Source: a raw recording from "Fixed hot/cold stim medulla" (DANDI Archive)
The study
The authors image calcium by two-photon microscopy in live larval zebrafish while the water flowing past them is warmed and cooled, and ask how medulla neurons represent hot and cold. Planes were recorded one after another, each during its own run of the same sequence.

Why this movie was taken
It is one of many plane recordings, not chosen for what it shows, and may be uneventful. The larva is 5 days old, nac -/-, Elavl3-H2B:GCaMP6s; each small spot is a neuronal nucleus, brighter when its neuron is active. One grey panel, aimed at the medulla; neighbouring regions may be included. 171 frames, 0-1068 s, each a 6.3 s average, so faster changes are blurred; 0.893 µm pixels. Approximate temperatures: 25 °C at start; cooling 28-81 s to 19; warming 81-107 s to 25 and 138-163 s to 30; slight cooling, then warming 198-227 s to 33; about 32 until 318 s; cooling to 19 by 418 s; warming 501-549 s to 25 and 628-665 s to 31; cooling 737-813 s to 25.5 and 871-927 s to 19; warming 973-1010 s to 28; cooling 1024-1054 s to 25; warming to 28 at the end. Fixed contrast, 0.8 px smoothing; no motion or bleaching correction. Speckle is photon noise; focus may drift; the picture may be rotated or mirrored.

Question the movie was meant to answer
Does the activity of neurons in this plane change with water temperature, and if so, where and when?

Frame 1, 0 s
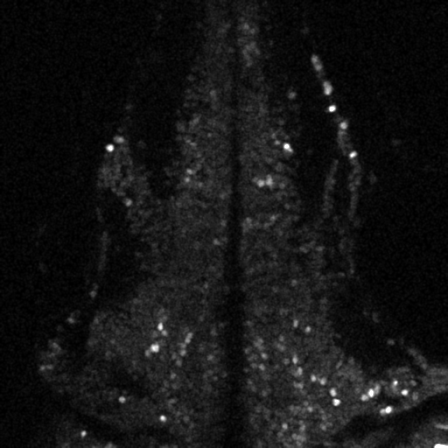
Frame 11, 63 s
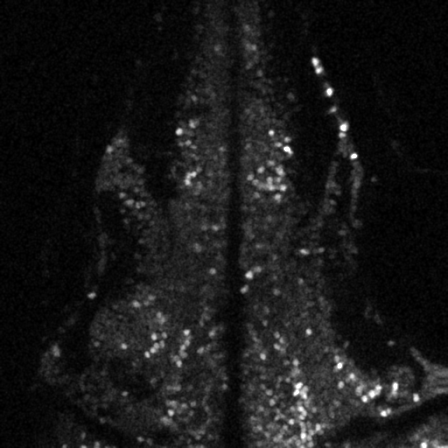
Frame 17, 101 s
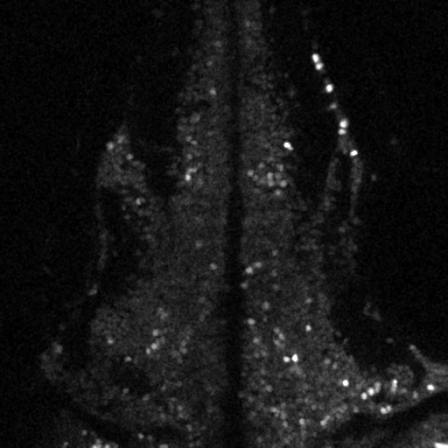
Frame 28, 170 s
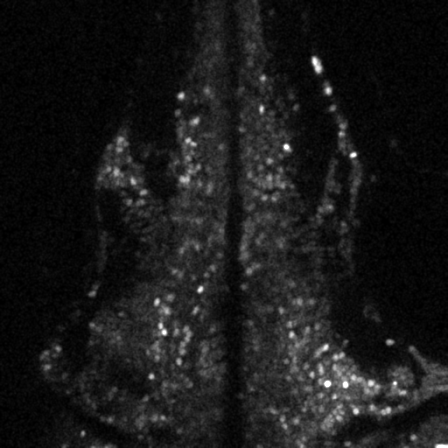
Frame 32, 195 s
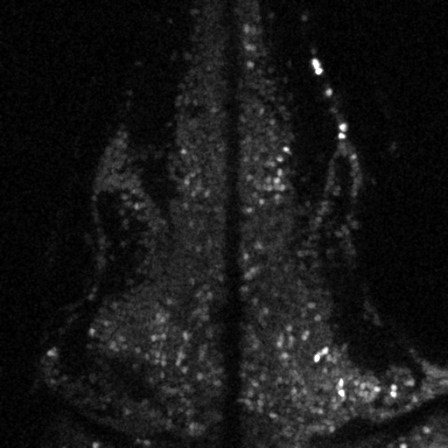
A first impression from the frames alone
Activity near 25 °C depends on thermal history. Seen: at about 25 °C reached from warm water (823-880 s) the arc is among the brightest structures although temperature is level and most of the hindbrain is quiet. At about 25 °C reached from 19 °C (119-151 s and 547-578 s) the arc is mostly weaker or has fewer bright cells, and the hindbrain is generally quiet. At 0-25 s the arc is also bright. If the previous run ended warm, as this one does, that start would also be 25 °C reached from warm. Inference: these cells may report cold relative to a slowly adapting reference, or keep a memory of cooling, which neither absolute temperature nor instantaneous rate explains.

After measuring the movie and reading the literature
Apparent temperature memory is probably mostly focus drift
A row of fish hindbrain neurons seemed to remember whether the water had been warm or cold, but the imaged slice had shifted in depth with temperature, and in a deeper recording spots at the same places are still lit after cold, so the picture gives no secure evidence of memory.

The reader noticed that a chain of nuclei at the inner edge of the rounded anterior mass, and one lateral nucleus across the midline, glow at 25 °C when the water has come down from warm but less when it has come up from cold. This is in the pixels: 6 of 7 measured nuclei are brighter after warm than in both after-cold windows, 5 of 7 by more than half.

The test that would decide the cause, the same nuclei at 25 °C in equal focus after both histories, cannot be run in this movie: the two histories never share a depth. What can be shown is that the windows view different slices. The picture slides with temperature and the mostly silent texture of the mass correlates with its after-warm appearance at 0.86 at the start but 0.67 and 0.54 after cold, shifting towards plane 9. Arc brightness follows a depth index that excludes the arc (Spearman 0.86 near 25 °C).

A second movie partly replaces the missing test. Plane 14 of the same fish, at 553-590 s and 25 °C after cold, lies approximately at plane 12's after-warm level (correlation 0.74). All 6 affected arc-area and lateral nuclei have a bright match there, and 4 of 6 are brighter after cold than after warm in that plane. Identity is inferred from position. Plane-wide, 48 affected nuclei recover to 0.62 of their after-warm value, near the 0.70 of 34 unaffected nuclei, whereas plane 12 had shown 0.30.

Several results go the other way. Only 23 of 48 affected nuclei reverse in plane 14, which is chance, and positions match nearly as well in its after-warm window, so this test is not specific to focus. The brightest arc position is dimmer after cold in plane 14 too (8.2 v 14.5). A filtered temperature signal predicts the arc somewhat better than depth alone (0.61 v 0.51). Two quiet after-cold frames are dimmer than their depth index suggests.

None of five other movies shows a comparable excess in cold-preferring nuclei; fish 76 has a small one of the same sign. Separately, the arc is low during or just after 3 of 6 warming ramps, those reaching about 28-31 °C; the two ramps to 25 °C do not clearly suppress it, so warming does not readily explain the finding. The mechanism is untested.

The record reports no such result and no source paper was found. False activity from axial movement is established (PMC7318612). Verdict: temperature memory is not supported; focus drift is the likeliest main cause (0.75), unproven for each cell. A structural red channel or z-stack would settle it.

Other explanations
1. Adapting set point or memory of cooling. For: temperature minus a 40 s running mean predicts the arc with cross-validated R2 0.61, better than depth alone (0.51); together 0.655; the brightest arc nucleus falls after cold in plane 14 as well. Against: 4 of 6 arc-area nuclei reverse in plane 14; no comparable population effect in 5 other movies. As main cause 0.12.
2. Silencing by warming with recovery. For: at similar depth index (0.31-0.42) the arc falls to 1.5 at 628-665 s and from 8.7 to 1.4 at 973-1017 s, and is 2.3-3.5 around 138-170 s, against 5.3-7.3 in the 32 °C hold; depth + warming rate R2 0.67 v 0.51. Against as the explanation here: seen in 3 of 6 warming ramps, all reaching about 28-31 °C. In the two ramps that end at 25 °C, the ones before the after-cold windows, it is still 6.3 (106 s) and 6.4 (527 s) at depth index about 0.30, then falls along with the index. Real suppression in ramps to 28-31 °C: 0.6; main cause of the finding: 0.1.
3. Bleaching: excluded, signal falls and returns.
4. Spontaneous brain-wide events: 597-628 s in the main movie lies outside the windows; plane 14 at 113-138 s has one, so that window was not used.

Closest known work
PMC7318612, opened (passages): two-photon imaging in behaving mice; axial displacement alone produced apparent activity changes that vanished after correction. Same: z movement locked to an experimental variable mimics tuning. Differs: mouse synapses and running, not thermal drift in zebrafish. Nothing beyond a further instance of this is left as new. PMC4843090, abstract only: cockroach thermoreceptors excited by cooling, inhibited by warming; resembles the residual warming suppression. PMC10624821, abstract only: ON responses to temperature change in fly second-order neurons. PMC8456632, abstract only: zebrafish behaviour at different bath temperatures; the abstract reports no thermal-history neurons.

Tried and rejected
Rigid registration alone leaves the effect, because the shift is also in depth. Plane 16 was unusable for depth matching (about 0.1-0.2 or failed). A general sign reversal in plane 14 was tested and not found: 23 of 48 affected nuclei, so my earlier use of reversal as proof is withdrawn. The idea that warming to 25 °C silences the arc was tested and not supported at the ends of the two ramps. Temperature-filter models cannot be separated from focus in one 18 min run.
Processing: each frame averages 6.3 s, which cannot create differences lasting 25-50 s; fixed contrast and 0.8 px smoothing apply to all frames. The single plane without depth correction can create them. Plane 14 was smoothed more (1.3 px), matched in checks, and has different gain, so values are normalised to the mass.

